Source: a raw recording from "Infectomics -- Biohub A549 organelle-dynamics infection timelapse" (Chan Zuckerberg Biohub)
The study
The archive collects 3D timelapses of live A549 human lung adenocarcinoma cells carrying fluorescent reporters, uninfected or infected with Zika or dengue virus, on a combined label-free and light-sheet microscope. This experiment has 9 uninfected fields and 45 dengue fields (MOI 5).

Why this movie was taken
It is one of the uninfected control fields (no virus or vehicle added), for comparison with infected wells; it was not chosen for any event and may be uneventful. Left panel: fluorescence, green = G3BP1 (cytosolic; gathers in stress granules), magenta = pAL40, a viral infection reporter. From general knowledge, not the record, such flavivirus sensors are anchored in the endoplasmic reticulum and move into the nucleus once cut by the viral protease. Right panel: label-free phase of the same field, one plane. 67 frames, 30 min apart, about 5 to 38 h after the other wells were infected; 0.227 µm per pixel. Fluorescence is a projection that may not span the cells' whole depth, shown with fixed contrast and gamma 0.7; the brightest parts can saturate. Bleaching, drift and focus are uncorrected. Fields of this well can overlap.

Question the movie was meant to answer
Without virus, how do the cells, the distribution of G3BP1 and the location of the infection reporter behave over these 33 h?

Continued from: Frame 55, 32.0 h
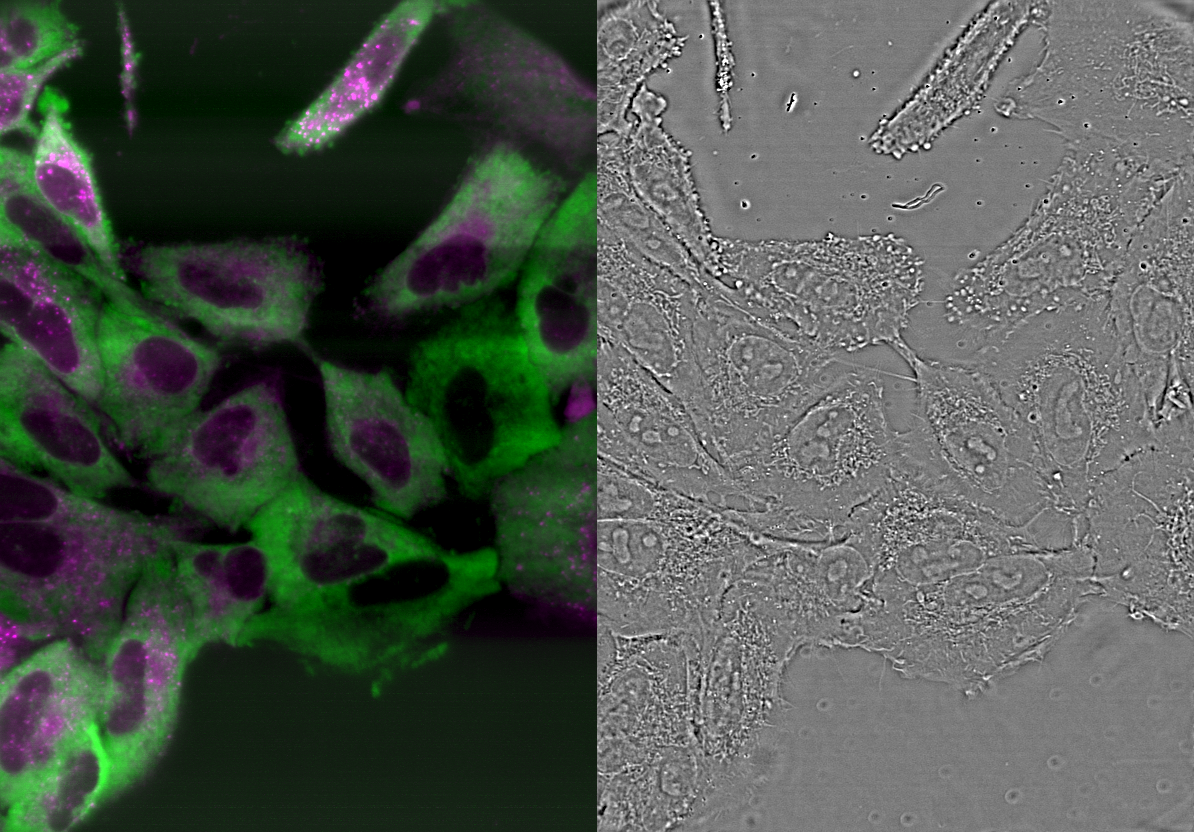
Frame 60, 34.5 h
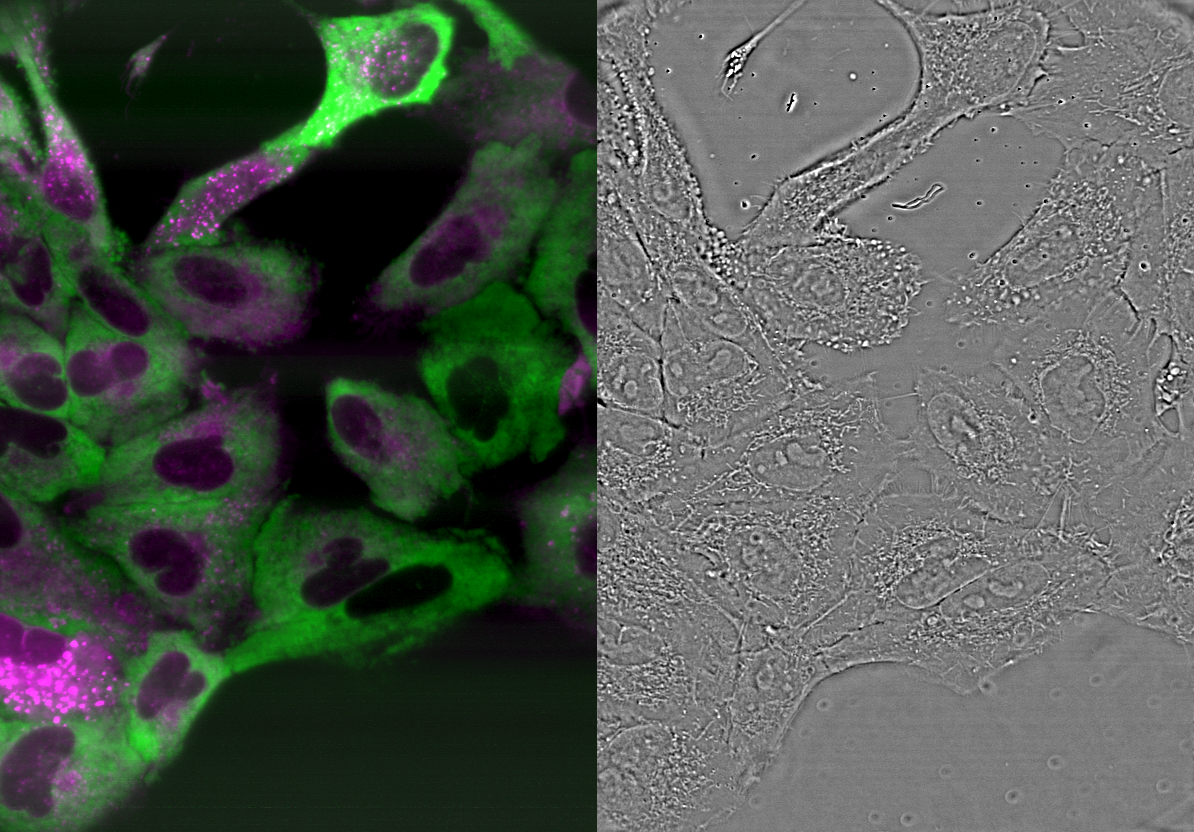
The uppermost pAL40-rich spindle cell now crosses open substrate and reaches the ruffling upper-left cell by 34.5 h. A G3BP1-rich cell enters behind it, touching its rear. The spindle's puncta spread along its body rather than massing in front, so forward clustering is not a fixed feature of migration here.

Inside the island, the strand linking the upper and central right-hand cells gives way by 33.5 h, and the pointed cell end recoils, suggesting the strand bore tension. Nearby nuclei reshape in opposite directions: one cleft nucleus smooths into an oval, while its upper-left neighbour stretches and appears as two rounded compartments by 34.5 h, without visible mitosis. That second nucleus also gains about half again in pAL40, becoming brighter than its own surrounding cytoplasm. Its exclusion of G3BP1 weakens in step, so a thicker cell or overlying cytoplasm probably contributes, though reporter inside the nucleus is possible. Uninfected nuclei can therefore drift above their baseline.

At the lower edge, two cells swap places: the one with the elongated nucleus moves inward and the smaller, lobed-nucleus cell outward, while a cell packed with pAL40 puncta enters from the left. Its brightness reflects an arrival, not sensor activation. The free edge pulls into a smooth arc, probably by actomyosin contraction.

G3BP1 shows no clear granules, though the bright newcomer may hide them; other nuclei show no clear pAL40 rise.

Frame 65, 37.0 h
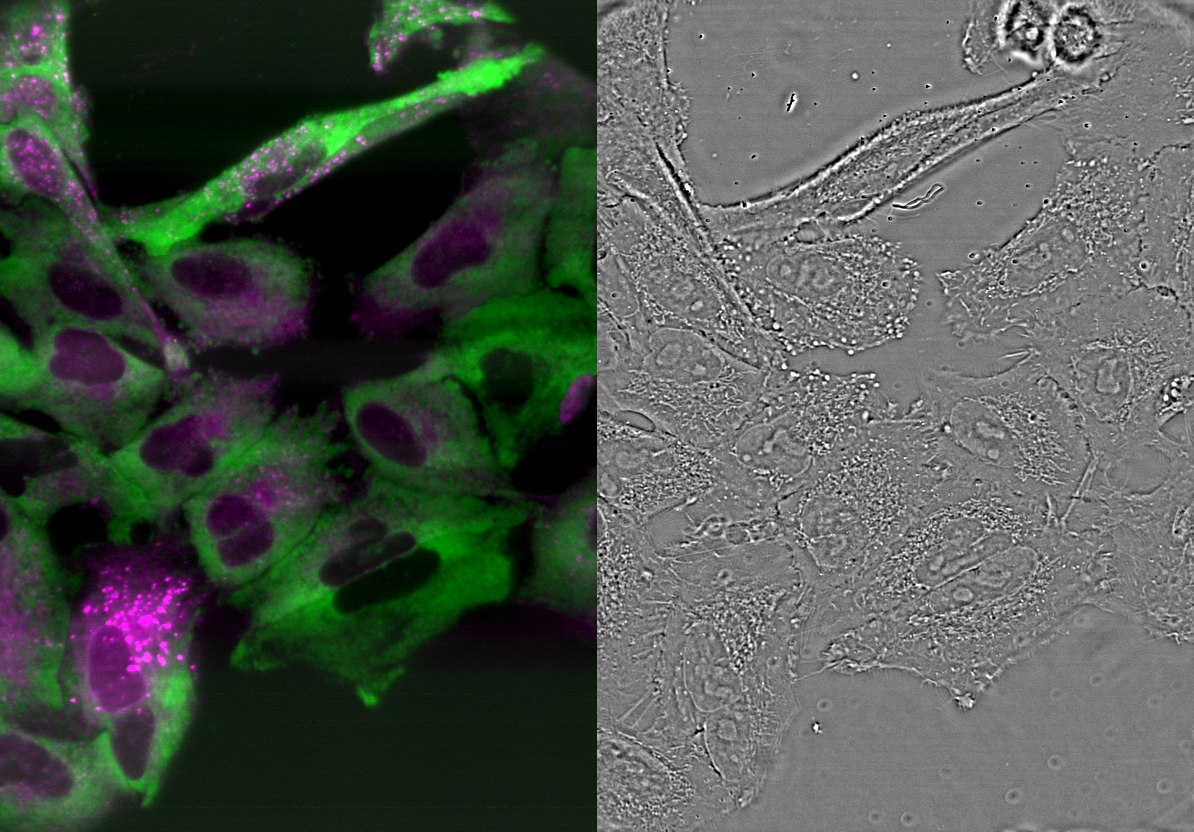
The island remodels by pulling free, spreading and overlapping. The G3BP1-rich newcomer releases its far attachment and slides along the pAL40-rich spindle cell by 35.0 h, the two appearing stacked, then stretches back to bridge the open substrate by 37.0 h. Above it, a puncta-rich cell trails a long tail until 36.0 h; a sphere then two rounded bodies follow in phase, probably the same cell dividing. Their fluorescence is weak, probably because they rise beyond the projected depth, while a flat cell edge beside them stays bright.

At the lower edge, the G3BP1-rich cell's link to its neighbour thins and breaks by about 36.0 h. The taut arc then becomes a ruffled fan, as expected if the link had held it under tension. The pAL40-packed cell moves inward and its puncta disperse toward its spreading side, consistent with vesicle transport; its nuclear haze may include overlying ER.

A blebbing upper-left cell extends a slender process across its neighbours. The double-compartment nucleus regains one broad outline, again showing reversible lobing. G3BP1 forms no clear granules, and nuclear pAL40 shows no general rise.

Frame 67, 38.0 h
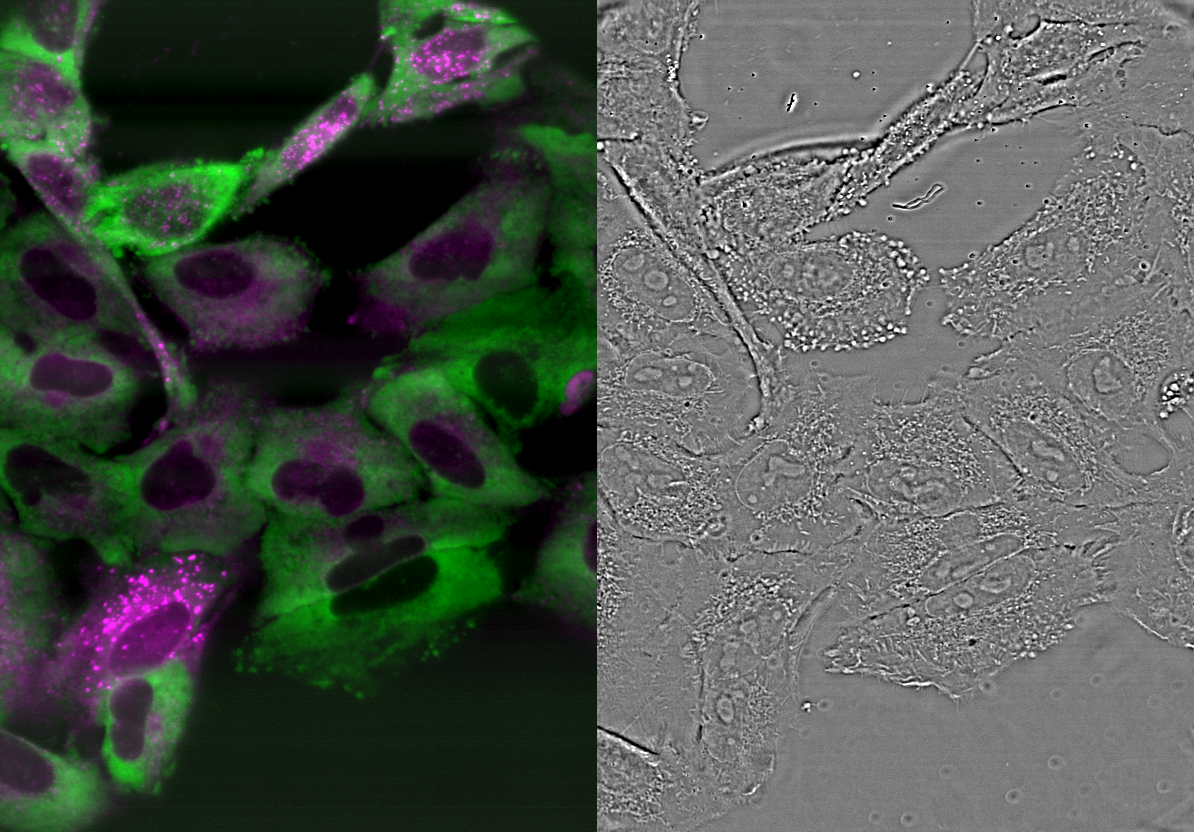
The dividing pair above the island finishes by respreading: one of the two round bodies is already flat by 37.5 h, and both are flat with visible nuclei by 38.0 h, supporting my division reading. One probable daughter slides along the cell bridge, though the older spindle cell emerging from the stack could look similar. Dense pAL40 puncta overlie both nuclei, so thickness or mitotic mixing could mimic sensor activation. The G3BP1-rich bridging cell meanwhile loses its far attachment and contracts into a blebbing lens against the island.

Centrally, the cell with the lobed nucleus crawls behind a ruffled front into the gap, meeting its right-hand neighbour by 38.0 h, while another gap closes behind it. The lower fan flattens and its G3BP1 thins, leaving bright beads at the margin, probably small ruffles or blebs. Below the pAL40-packed cell, a smooth nucleus becomes indented without mitosis.

The control ends as it began: motile, dividing cells, G3BP1 without clear granules, and pAL40 largely cytoplasmic and punctate above a variable nuclear haze.

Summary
Uninfected A549 cells grow as a motile island that remodels through crawling, contraction and division while their stress machinery stays quiet. At 5 h a few spread cells surround open gaps. By 12.5 h migration has closed many of these, led by a pAL40-rich cell with puncta ahead of its nucleus. Two neighbours divide around 11 h and four more cells between 19 and 21 h, with probable divisions at 12–13 h, 26.5–27 h and 36–38 h. Rounding, cleavage and nuclear rebuilding often fit within 30–60 min, and daughters respread, sometimes blebbing for hours, into the island. Cells also circle each other (15–18 h), enter from outside and exchange places. After about 25 h contraction reopens central gaps and strands snap, while protrusions close others up to 38 h. The common shift at 24.5–25.5 h is sample drift. G3BP1 stays dispersed in the cytosol, brightening where cells thicken. pAL40 remains a cytoplasmic haze with thin nuclear rims, fitting ER and nuclear-envelope anchoring, plus puncta, probably vesicular, that often shift toward the spreading side.

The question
The movie answers this partly, with a clear overall trend. Without virus, the cells stay motile and proliferative, and blebbing cells that could be followed generally recovered; one shrunken, refractile, G3BP1-free body holding pAL40 at the right margin (29.5–38 h) may be a dead cell's remnant. G3BP1 remains diffuse and excluded from nuclei, without a stress granule response (5, 12.5, 25, 30 and 38 h); one 3 µm round body at 7.5 h was gone by 8 h. pAL40 stays mainly cytoplasmic: in cells that could be measured, nuclei typically carry about three quarters to 0.85 of the signal around them, and the brightest reach about 1.4–1.5. In a dengue field of this experiment the same ratio climbs from about 0.65 to 5 or more, and some cells there hold clear G3BP1 granules, so both responses would have been recognisable here. Both reporters also dim over the first day. Projection, saturation in bright cells and 30-min sampling could still hide small or brief granules. One field cannot show how typical this is, though two others of the well show no granule rise and no comparable pAL40 shift.

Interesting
1. Cellular pAL40 signal about halves and its puncta per area fall by about 40% between 5 and 25 h; later bright cells are often arrivals from outside. G3BP1 also falls by about a third, and both decline in other fields of the well. Bleaching is therefore the simplest cause; thinner cells, dilution by division or lysosomal degradation may add. The trend is fairly sure, the cause is not. Compare unimaged fields, and add LysoTracker or bafilomycin.

2. Nuclei become lobed after division, and some smooth again or re-cleft without mitosis. This could reflect a compliant envelope under cytoskeletal force, or missegregation. The shape changes are fairly sure, though overlap confuses some. Image H2B and lamin in 3D, stain lamin A/C, and inhibit myosin or microtubules.

3. Nuclear pAL40 haze can rise without virus: rebuilt nuclei are briefly hazier (20 h), and one interphase nucleus gains about half by 34.5 h as its G3BP1 exclusion weakens. Reporter may be trapped at envelope reassembly then exported or diluted, or thick cells may simply place more cytoplasm over the nucleus. Confidence is moderate. Measure single optical sections against a cytosolic reference, with an uncleavable sensor and an export inhibitor; infected fields need mitotic cells scored separately.

